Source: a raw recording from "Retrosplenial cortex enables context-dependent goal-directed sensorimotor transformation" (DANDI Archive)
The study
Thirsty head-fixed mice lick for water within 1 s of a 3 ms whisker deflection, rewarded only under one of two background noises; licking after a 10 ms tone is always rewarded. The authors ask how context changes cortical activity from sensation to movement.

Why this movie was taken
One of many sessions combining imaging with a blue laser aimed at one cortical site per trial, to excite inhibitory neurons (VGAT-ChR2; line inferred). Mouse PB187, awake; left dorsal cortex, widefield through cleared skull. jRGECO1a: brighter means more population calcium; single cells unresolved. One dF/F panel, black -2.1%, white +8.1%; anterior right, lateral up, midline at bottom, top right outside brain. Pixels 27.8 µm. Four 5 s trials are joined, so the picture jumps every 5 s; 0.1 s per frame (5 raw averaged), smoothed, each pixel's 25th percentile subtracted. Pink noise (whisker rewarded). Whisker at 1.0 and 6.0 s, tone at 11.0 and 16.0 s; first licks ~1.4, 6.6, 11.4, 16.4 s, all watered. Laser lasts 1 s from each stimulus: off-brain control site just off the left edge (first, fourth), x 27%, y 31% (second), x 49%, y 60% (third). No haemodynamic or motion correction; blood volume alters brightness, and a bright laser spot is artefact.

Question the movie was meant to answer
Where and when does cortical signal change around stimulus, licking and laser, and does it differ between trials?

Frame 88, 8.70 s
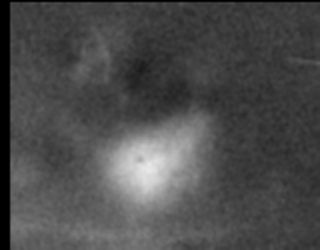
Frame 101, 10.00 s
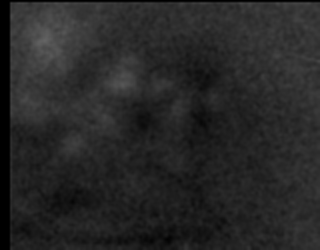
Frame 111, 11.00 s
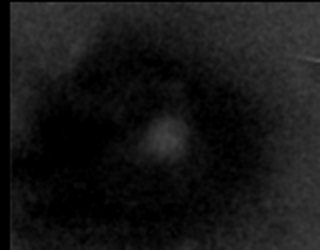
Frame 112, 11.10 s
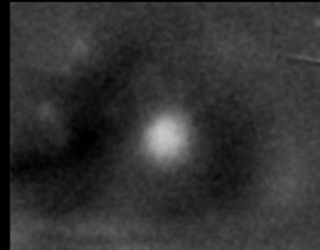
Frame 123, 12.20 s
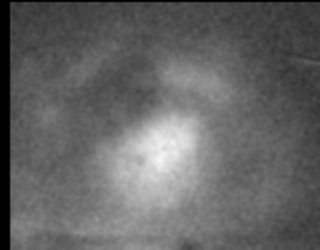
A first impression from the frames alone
Vessels stand out bright at each laser target after the light is off, suggesting a local blood response. Seen: an arch-like line appears at the lateral target at about 7.9-8.7 s. A branched line crosses the central target from 12.5 s, stays clear at 13.0-13.6 s and fades by 14.2-14.7 s. It is mostly one-sided and bright, whereas pure shifts usually give paired bright and dark edges. Before the trial 4 tone, a segment at about the same place is dark (15.9-16.2 s). Known: interneurons release vasoactive signals, blood responses peak 1-3 s after activity, and blue light can dilate vessels even without opsin. Inference: higher venous oxygenation or a change in vessel width follows illumination and distorts later calcium readings there. Against laser specificity: a weaker line near the central site is also present at 9.0-9.6 s, after the lateral laser.

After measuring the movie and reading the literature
Surface vessels brighten around a cortical laser spot
In 6 of 9 trials in two mice, one second of blue light on a patch of cortex was followed for up to about three seconds by surface vessels there looking brighter than the tissue beside them, which fits a local rise in blood flow and oxygen but was not tested directly; licking also brightens some of the same vessels.

First, what is missing. There is no haemoglobin channel, no confirmed genotype, no opsin-negative mouse lit at the same sites and no raw frames to register. The cause is therefore inferred.

Activating cortical inhibitory neurons silences their neighbours but can also act on blood vessels. High-pass maps show an arch of bright lines at the lateral laser target in trial 2 and a branched tree at the central target in trial 3. The arch stands 0.5-0.6% above flanking tissue until 9.5 s and is absent in the other trials. The central tree reaches 0.95%, but it also brightens when the laser pointed off the brain and after licks without any laser. The first reader's doubt was right: part of it follows licking, reward or movement. The dark line before the last tone is ordinary, since these vessels are relatively dark before every stimulus.

In 6 of 9 on-brain trials, in two mice with inferred ChR2, the strongest bright vessel pattern lay within 1 mm of the spot; about one would be expected by chance. Four of the six had no lick response. Three trials failed, one at a site that had been positive in the trial before. In the clearest single trial (mouse PB188, no stimulus, no lick) a vessel running about 2.8 mm from the spot towards the midline gained 0.5% relative to its flanks; both were below their own baselines, so the brightening is relative. A mouse that probably lacks ChR2 gave 0 of 3, but its vessels are poorly visible, its light artefact was weaker, and 6 of 9 against 0 of 3 is not significant. Opsin dependence is not shown.

The best reading is local hyperaemia triggered by interneurons (about 65%), seen because draining veins lose deoxyhaemoglobin, which absorbs the red emission (filters; the rest is inference). Dilation by blue light itself, reported in naive anaesthetised mice, stays open at about 20%. Motion is unlikely from single-signed profiles, though untested by registration.

The source paper does not mention vessels, blood or haemodynamics; it reports local photoactivation of the indicator. Its analyses concentrate on the first few hundred milliseconds, before the post-laser vessel signal. The physiology is known: interneuron stimulation clears deoxyhaemoglobin from draining veins, and VGAT-ChR2 light dilates arterioles. What is left is a caution about reading calcium in the seconds after silencing. Reflectance imaging and opsin-negative mice lit at the same sites would settle the cause.

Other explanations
1. Opsin-independent dilation by blue light, about 20%. For: reported in naive anaesthetised mice (PMC5290324), and the opsin contrast here is not significant. Against: 0 of 3 in PB206; PMC7174996 saw none in wild types with its own light. Cannot be excluded.
2. Lick-, reward- or movement-driven hyperaemia. About 85% that it contributes to the central tree of the main movie: present with the laser off-brain and in no-laser lick trials. About 4% as the whole explanation, since 4 of the 6 clear trials had no lick response.
3. Rebound of excitatory activity after light-off drives the flow: about 10%. For: signal near the spot is high after light-off in main trial 3 (a check display). Against: in one PB188 trial flanking tissue stays below baseline while the vessel gains contrast. Uncorrected blood absorption makes that tissue signal itself ambiguous.
4. Motion: under 5%; single-signed profiles near the spot, but registration was not possible.
5. Residual photoactivation or the dF/F ratio: under 5%. Photoactivation should form a disc, not lines reaching 2.8 mm. Smaller dF/F swings at vessel pixels would give contrast in PB188 trial 3 during the laser too, yet vessel and tissue then fall equally (-1.34, -1.35).

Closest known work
Nearest: PMC7174996 (opened, passages). SST- or nNOS-interneuron stimulation gives local hyperaemia with a clear fall in deoxyhaemoglobin in draining veins, and nothing in wild types. Same physiology as proposed here; differs in cell class, anaesthesia and haemoglobin imaging.
PMC4933561 (Uhlirova 2016; opened, passages): VGAT-ChR2 light gives arteriolar dilation then constriction, persisting with glutamatergic transmission blocked. It cites Anenberg 2015 for increased blood flow (not opened). Differs: two-photon arterioles, not veins.
PMC12180670 (opened, passages): repeats the draining-vein result for nNOS interneurons.
PMC5290324 (opened, passages): blue light alone dilates arterioles in naive mice; the main rival.
PMC11177117 (opened, passages): jRGECO1a widefield system with haemoglobin channels; no interneuron silencing in the passages read.
PMC12119086 (opened, passages): haemodynamic occlusion in GFP imaging; includes opto light as a visual stimulus, no interneuron silencing in the passages read.
Left as new: only that the vessel pattern is visible in single trials of an uncorrected red-calcium silencing experiment. Not found in print in a limited search (10 searches, openly licensed papers).

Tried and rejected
A dark-vessel event before trial 4: rejected, central-tree contrast is negative before every trial. Laser specificity of the whole central tree: rejected. My first tally of 7 of 9 positive trials: cut to 6, because in PB187 rec_16214073 trial 4 the strongest pattern was far from the spot. Transit delay along the PB188 vein: beyond the spot half-rises are 2.1-2.2 s, indistinguishable at 0.1 s sampling; the segment at the spot is contaminated by the light artefact. Onset in vessels overlapping the spot: unreadable for the same reason. First ridge analysis failed on a library argument and was rewritten. One literature search was refused, none left.

Could processing have made it? Per-pixel percentile subtraction and trial splicing cancel in within-trial differences; 5-frame averaging and 0.8 px smoothing cannot create lines near the laser site. Division by F0 could magnify an additive light change at dark vessels; this cannot be checked without raw brightness. The excerpt ends 3 s after light-off, so full recovery was not seen.

